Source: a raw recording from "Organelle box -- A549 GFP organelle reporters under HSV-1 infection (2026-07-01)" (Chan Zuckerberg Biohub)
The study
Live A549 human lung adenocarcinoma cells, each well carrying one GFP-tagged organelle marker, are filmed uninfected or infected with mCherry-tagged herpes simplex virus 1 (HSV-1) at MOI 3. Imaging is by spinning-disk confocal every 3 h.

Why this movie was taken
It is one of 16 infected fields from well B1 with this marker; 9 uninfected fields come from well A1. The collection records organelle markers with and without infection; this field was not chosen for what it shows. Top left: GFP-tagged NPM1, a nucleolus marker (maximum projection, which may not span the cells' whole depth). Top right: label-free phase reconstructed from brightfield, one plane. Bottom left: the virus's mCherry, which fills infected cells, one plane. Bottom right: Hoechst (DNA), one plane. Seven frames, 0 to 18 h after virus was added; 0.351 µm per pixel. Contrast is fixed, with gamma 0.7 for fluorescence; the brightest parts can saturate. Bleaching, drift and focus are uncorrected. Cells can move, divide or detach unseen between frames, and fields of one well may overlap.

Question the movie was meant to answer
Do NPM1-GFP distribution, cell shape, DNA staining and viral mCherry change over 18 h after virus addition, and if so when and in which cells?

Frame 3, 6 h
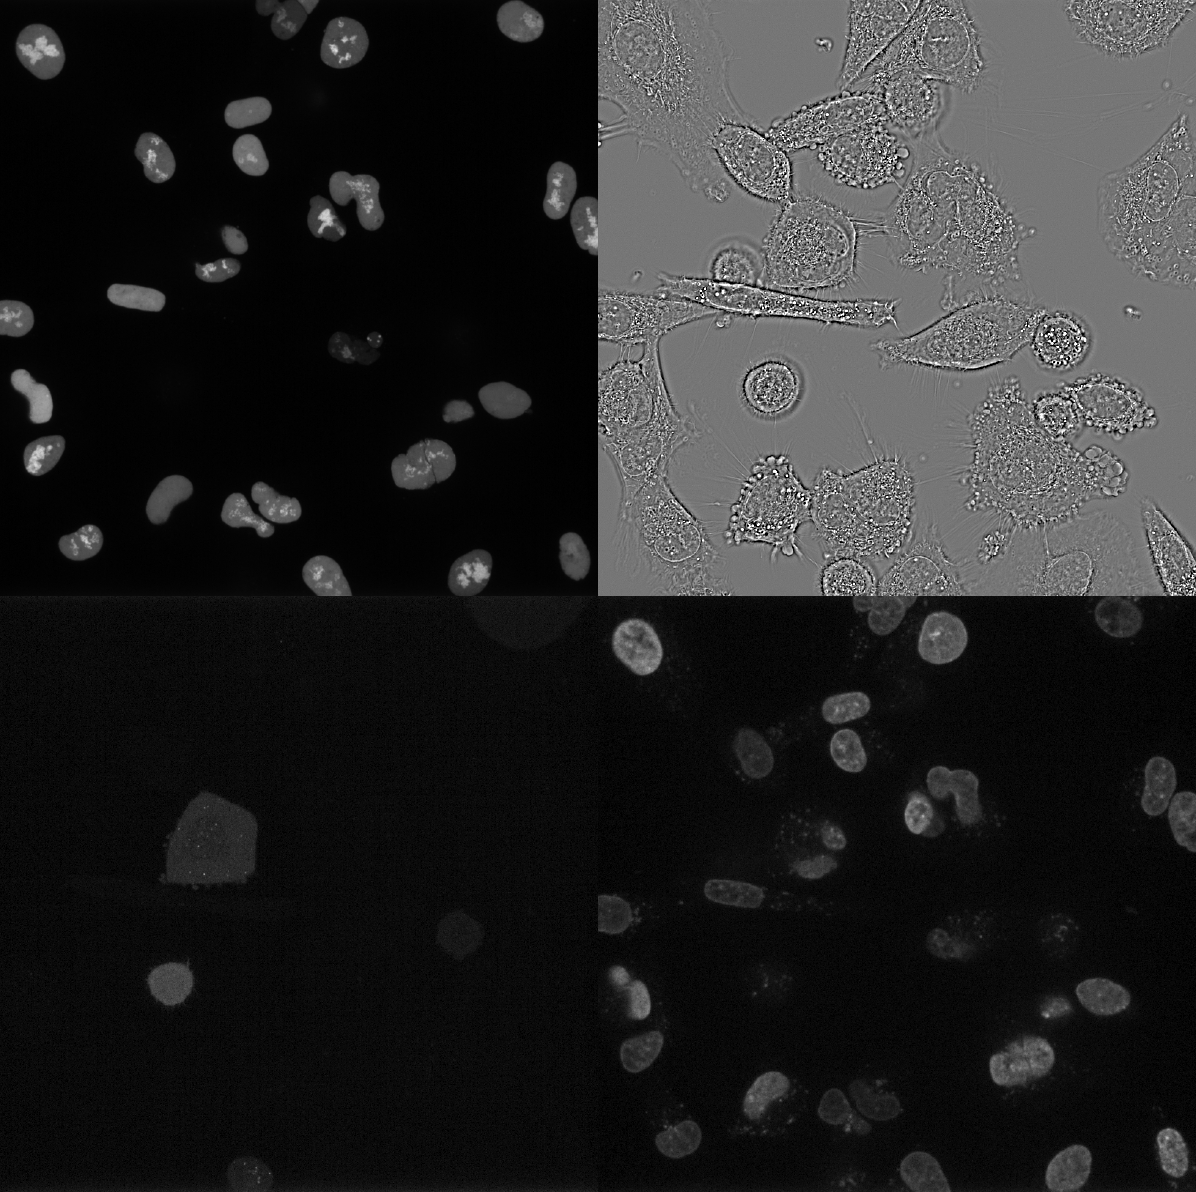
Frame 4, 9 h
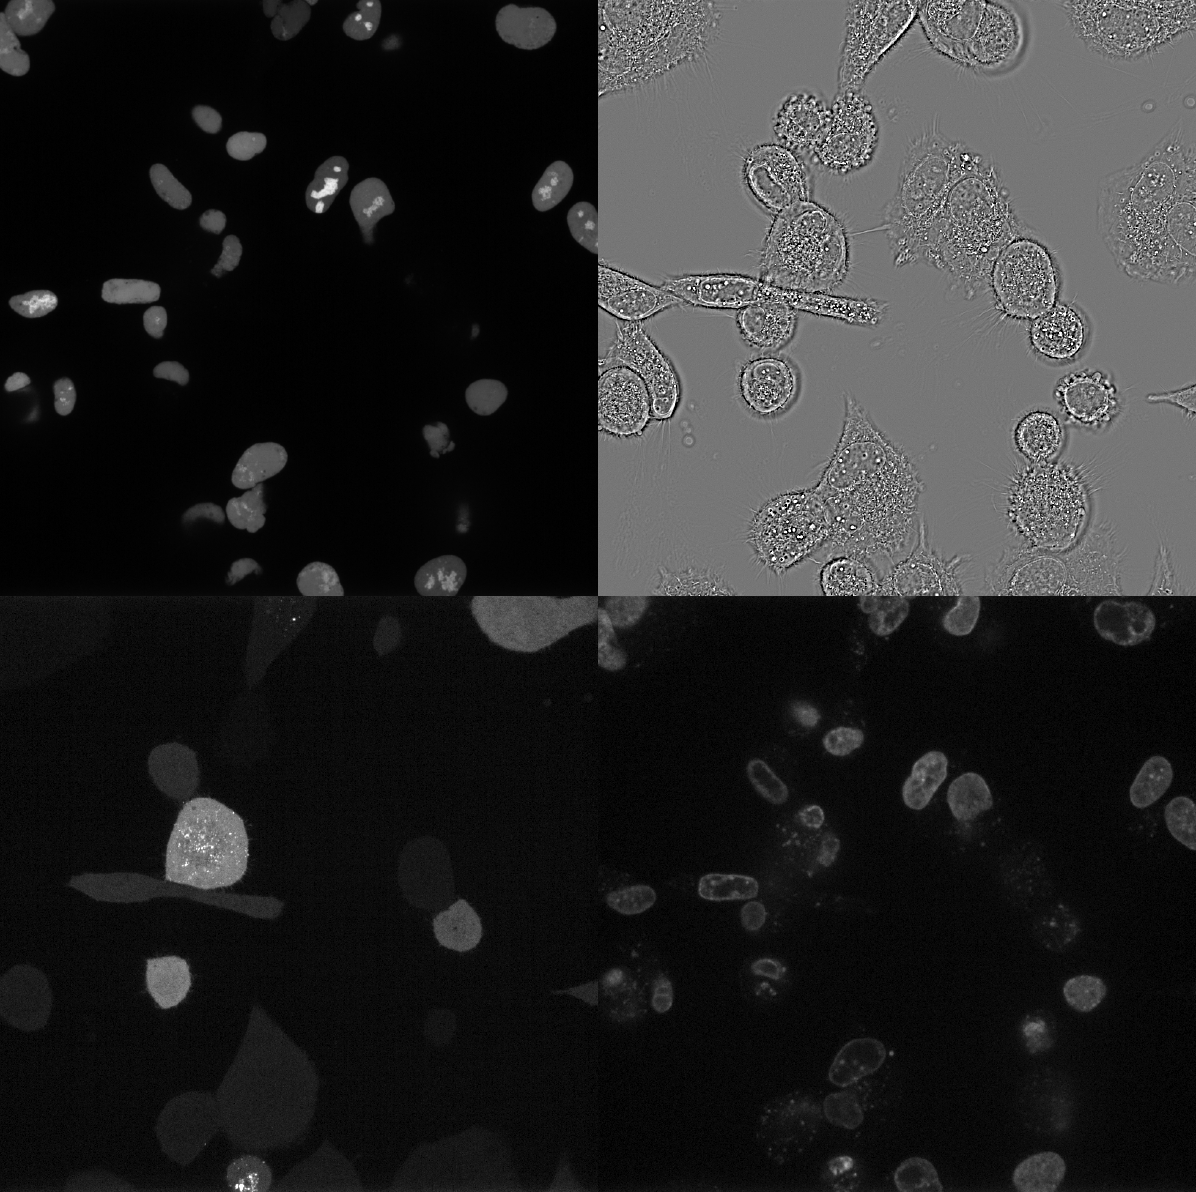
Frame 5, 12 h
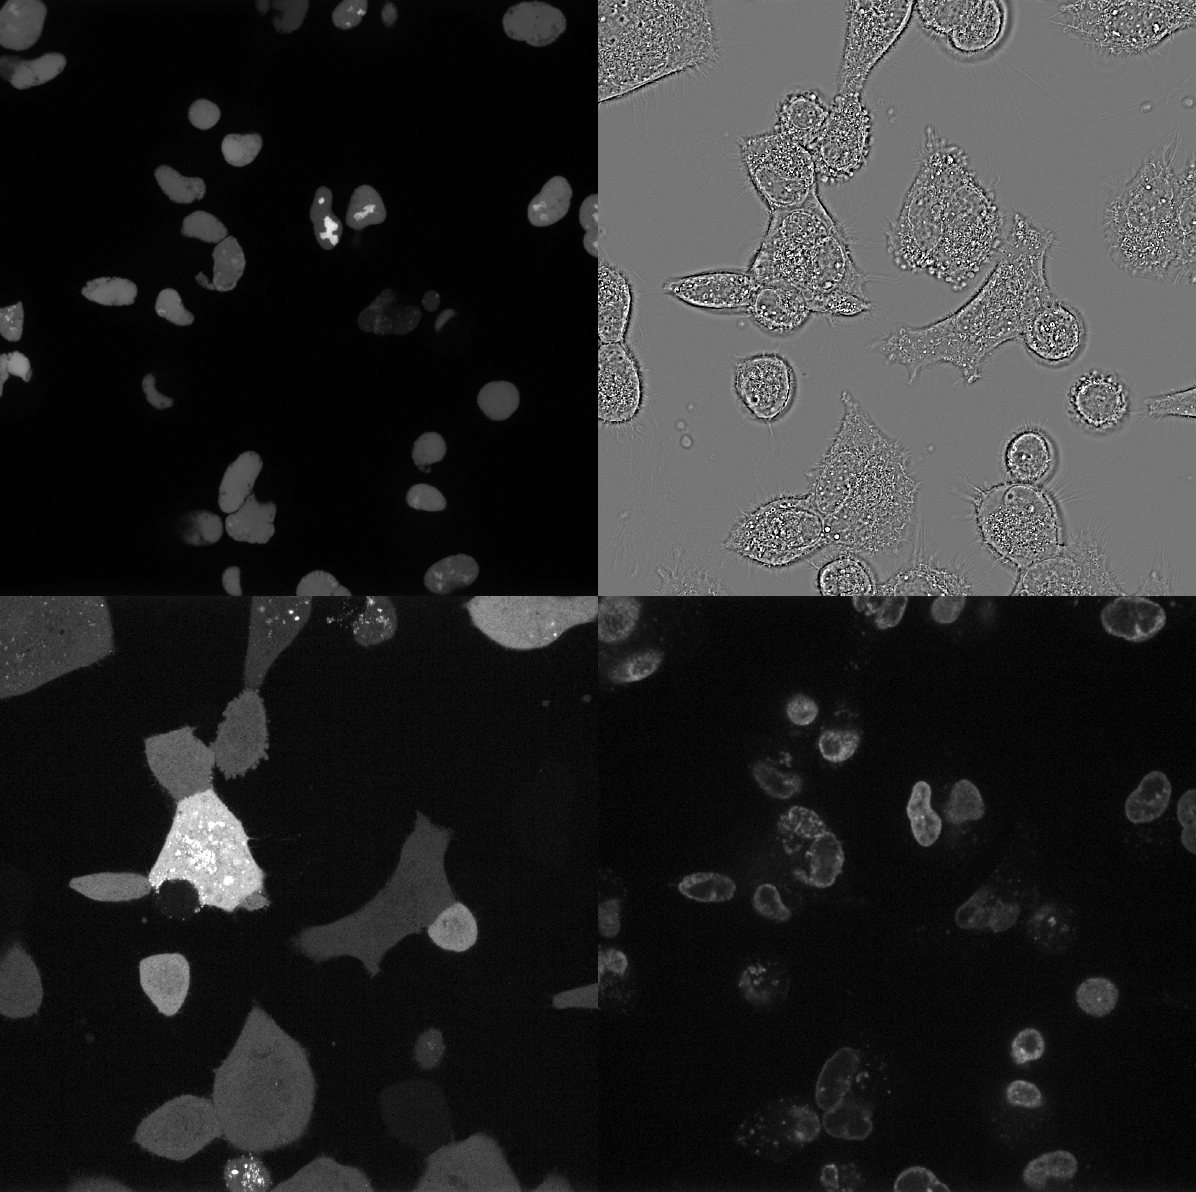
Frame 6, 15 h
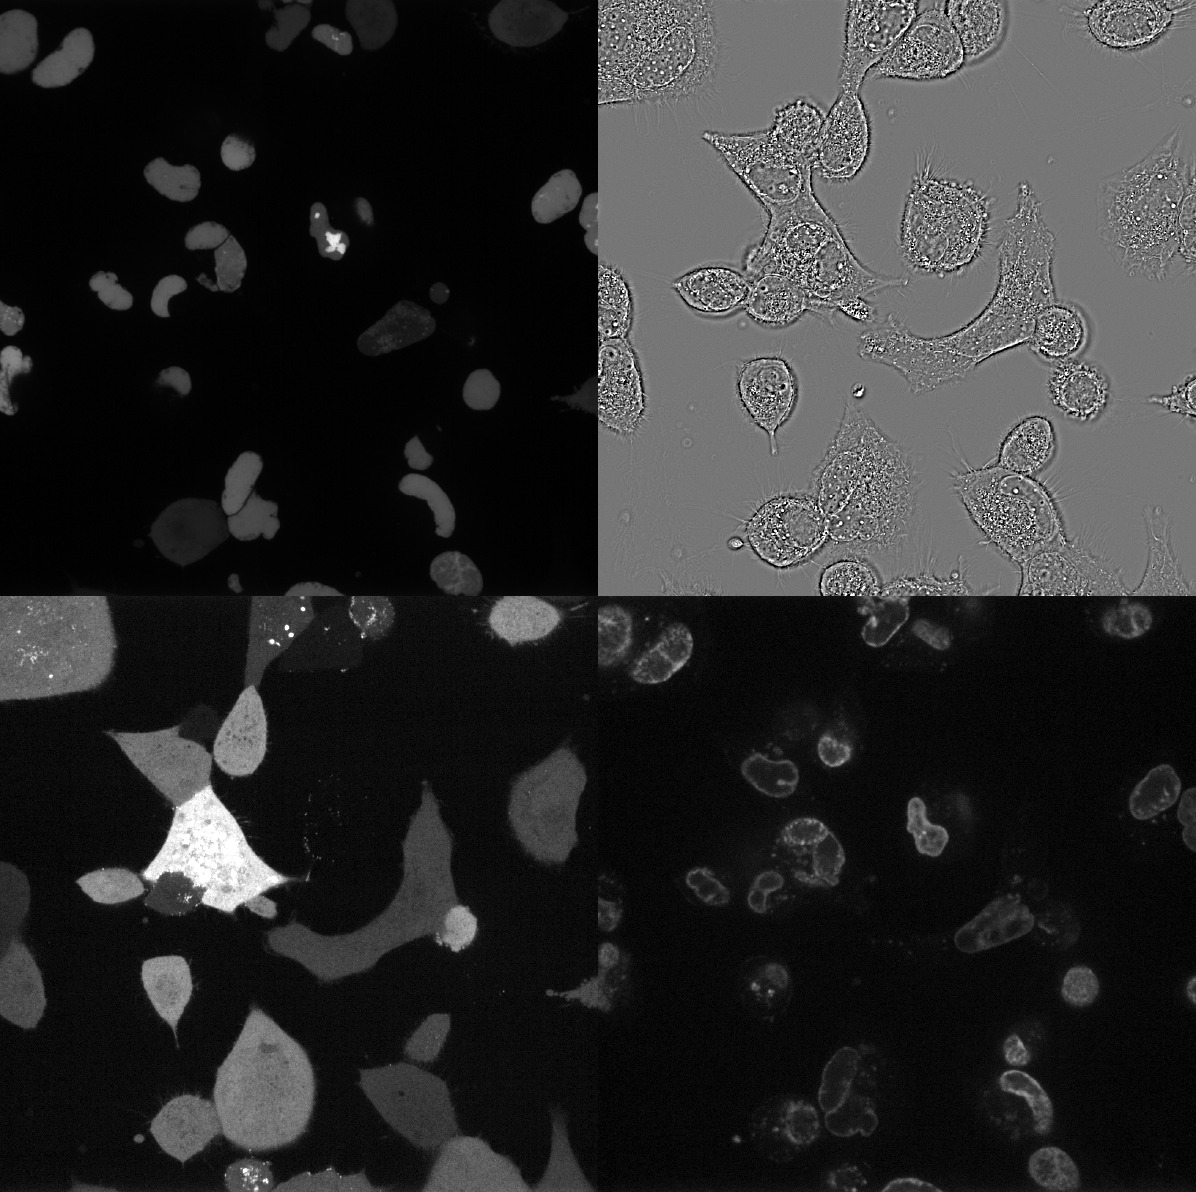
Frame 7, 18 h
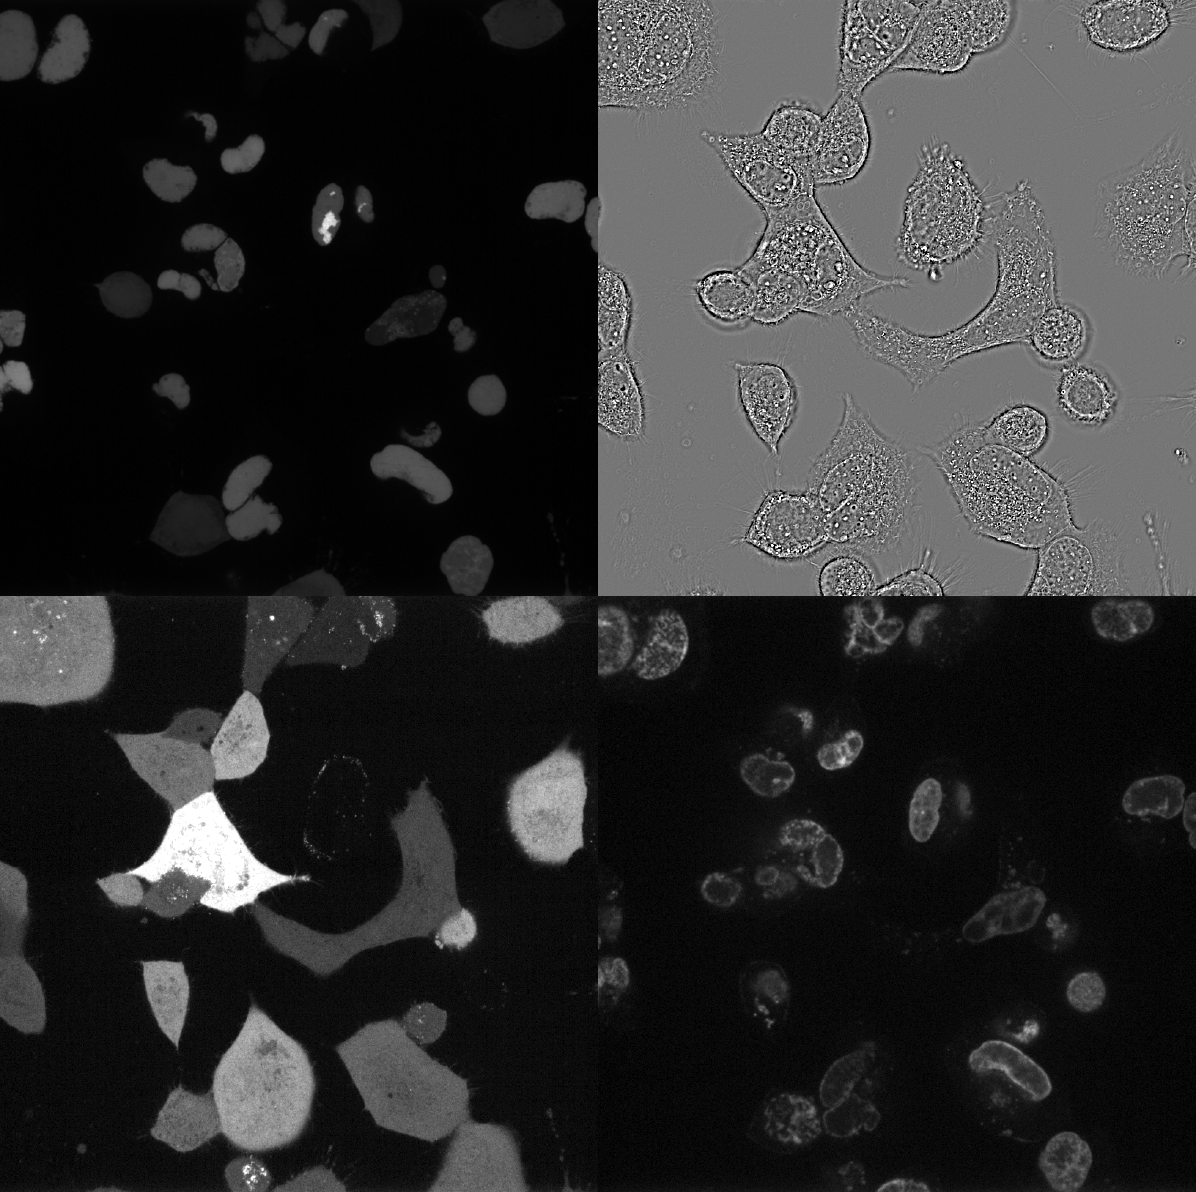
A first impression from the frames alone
One cell keeps dense NPM1 nucleoli and no diffuse mCherry to 18 h among infected neighbours. Seen: by 18 h nearly all nuclei are uniform for NPM1 and lie in mCherry-positive cells. This cell keeps compact, bright nucleoli, with chromatin still filling its nuclei and no diffuse mCherry. It was already unusual at 0 h, with faint cytoplasmic NPM1-GFP around one nucleus. Inference: it may have escaped infection, blocked it after attachment, or been in a pre-existing state (very high NPM1-GFP, binucleate, stressed or interferon-primed) that makes it less permissive. At MOI 3, Poisson statistics predict about 5% uninfected cells, so chance is a serious alternative.

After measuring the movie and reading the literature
Rare virus-negative cell keeps its nucleolus
One of the few cells showing no cell-filling viral fluorescence 18 hours after herpesvirus was added also kept a bright, compact nucleolus in one of its two nuclei, and such cells are about as rare as chance alone would predict.

What could not be tested comes first. Whether this cell was uninfected, abortively infected or late needs ICP4 or viral DNA staining, and these movies contain neither. One or two independent holdouts cannot support a test of 0 h predictors.

HSV-1 is known to scatter NPM1 out of nucleoli, in part through its protein UL24. The main field shows this: median nucleolar contrast fell from 3.18 to 1.17, starting by 3 h, before mCherry rose. Uninfected fields kept high contrast.

One cell, or overlapping pair, departs from this. Its left nucleus kept a compact nucleolus (contrast 5.6 at 18 h, near the control range), and its body had no diffuse mCherry (13.18 against background 13.16). In four infected fields of one well, 3 of 109 nuclei combined low mCherry with contrast above 2, two of them from this pair.

The description needs narrowing. The right nucleus lost contrast by 3 h and later leaves focus. At 0 h cytoplasmic GFP surrounds only the left nucleus, so 'binucleate' is doubtful. NPM1-GFP was not high; the left nucleus had the lowest median of 34. The cell shrinks and collects mCherry puncta at its margin late. Projection could not produce the difference, since all nuclei were projected alike, but it could hide that two cells are stacked.

Chance explains the frequency adequately: 6 of 109 nuclei (5.5%, interval 2.0-11.6%) were at control mCherry levels at 18 h, against 5% by Poisson. The nuclei are not independent, and half of the six lack a preserved nucleolus, so the match is weak. The proposed marker, cytoplasmic NPM1 at 0 h, failed: 3 of 3 other such cells became infected.

Evidence against my reading deserves weight. Of 11 nuclei that looked like holdouts at 12 h, 7 matched mCherry-positive nuclei by 18 h and one more had lost contrast. Delay is therefore a serious rival, which I raise to about 25%; the early change in the right nucleus and the retraction also favour it. Contrast below 2 is imperfect too: 13 of 81 control nuclei fall there.

I put ordinary escape or abortion at about 65%. The nearest paper opened reports 45% ICP4-negative fibroblasts at MOI 2, read as abortive; others link permissiveness to cell cycle and density. What remains new is only one A549 cell or pair in which a retained NPM1 nucleolus goes with absent mCherry. It is useful as an internal comparison for NPM1 dispersal. Its cause is untested, and it is not evidence of a resistant state.

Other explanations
1. Late or slow infection, not yet reporter-positive (about 25%). For: most nuclei of the same class at 12 h later turned positive; the right nucleus changed by 3 h; the cell retracts. Against: the left nucleus is unchanged for 18 h, while in the population contrast falls before or with mCherry (1.40 with mCherry 26 at 9 h).
2. Pre-existing resistant state marked by cytoplasmic NPM1, high NPM1 or binucleation (about 5%). For: cytoplasmic NPM1 was present at 0 h. Against: 3 of 3 similar cells were infected; NPM1 was not high; binucleation is doubtful.
3. Interferon-primed or bystander-protected (about 5%). No readout in these movies.
4. Two overlapping cells with different states. Fits the 0 h GFP and the unequal nuclei, and is compatible with the best reading or rival 1. Neither shows diffuse mCherry.
5. Artefact of projection, focus, bleaching or saturation. GFP is a maximum projection, which could exaggerate nucleolar contrast or merge stacked cells, but it is applied to every nucleus, and contrast is a within-nucleus ratio. It cannot explain the left nucleus differing from its neighbours; no pixel of its nucleus was saturated. mCherry is one plane, but neighbours in that plane are bright and the left nucleus is sharp in Hoechst. The right nucleus at 15-18 h may be a focus effect. Three-hour gaps limit identity tracking, though the bright left nucleus was found in all seven frames.
6. Margin puncta are the cell's own infection. Disfavoured: they rise from 12-15 h, trace the rim and also ring an unrelated mCherry-negative rounded cell at 18 h. Material from neighbours is likelier, but untested.

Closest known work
NEAREST: PMC6570482 (opened, passages). HSV-1 ICP4-YFP in fibroblasts at MOI 2: 818 of 1814 exposed cells (45%) were ICP4-negative at 5 h, read as abortive infection; fewer than 1% of ICP4-negative cells had nuclear IRF3. Same: negative cells among infected ones in a fluorescent-reporter infection with live imaging. Differs: cell type, immediate-early reporter, no NPM1. What is left as new is only the pairing of a retained NPM1 pattern with reporter negativity in one A549 cell or pair.

PMC5676043 (opened, passages) and commentary PMC5750403 (opened): cell-cycle stage, motility and density predict viral expression; 70% of dividing cells show no additional expression after mitosis. Differs: 12 h movies at MOI 0.5; the passages read show no NPM1 holdout.

PMC10374626 (opened, passages): in HeLa, cell-state features predict infection and uninfected neighbours of infected cells change. Differs: multiplexed staining at set times, lower MOI.

PMC3019417 (opened): HSV-1 redistributes B23/NPM1 through UL24, so dispersal is expected in infected cells. Differs: no single-cell outcome.

PMC4810564 (search result only): superinfection exclusion; a lead, not tested.

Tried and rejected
- NPM1 level as predictor: the left nucleus had the lowest of 34 medians at 0 h.
- Cytoplasmic NPM1-GFP at 0 h as predictor: 0 of 3 other such cells stayed negative.
- Division at 0 h as predictor: two divisions (B_1_15, B_1_1) left no recognised mCherry-negative, nucleolus-preserved daughter, but daughters could not all be followed.
- mCherry-negative equals intact nucleolus: false. Main x486 y394 (mCherry 14, contrast 1.12) was blebbing and low in contrast from early on, probably damaged; B_1_15 x252 y285 (mCherry 13, contrast 1.15) is another.
- mCherry-positive equals complete loss: false. Two bright nuclei in B_1_1 keep contrast 2.4-2.6.
- Stability of the class: only 3 of 11 such nuclei at 12 h remained at 18 h.
- First outline mask included halo and neighbours; remade with a tighter threshold, usable at 12-18 h.
- Correction to my first draft: mCherry-negative nuclei at 12 h were 28 of 116.
- No formal enrichment test: too few independent holdouts.

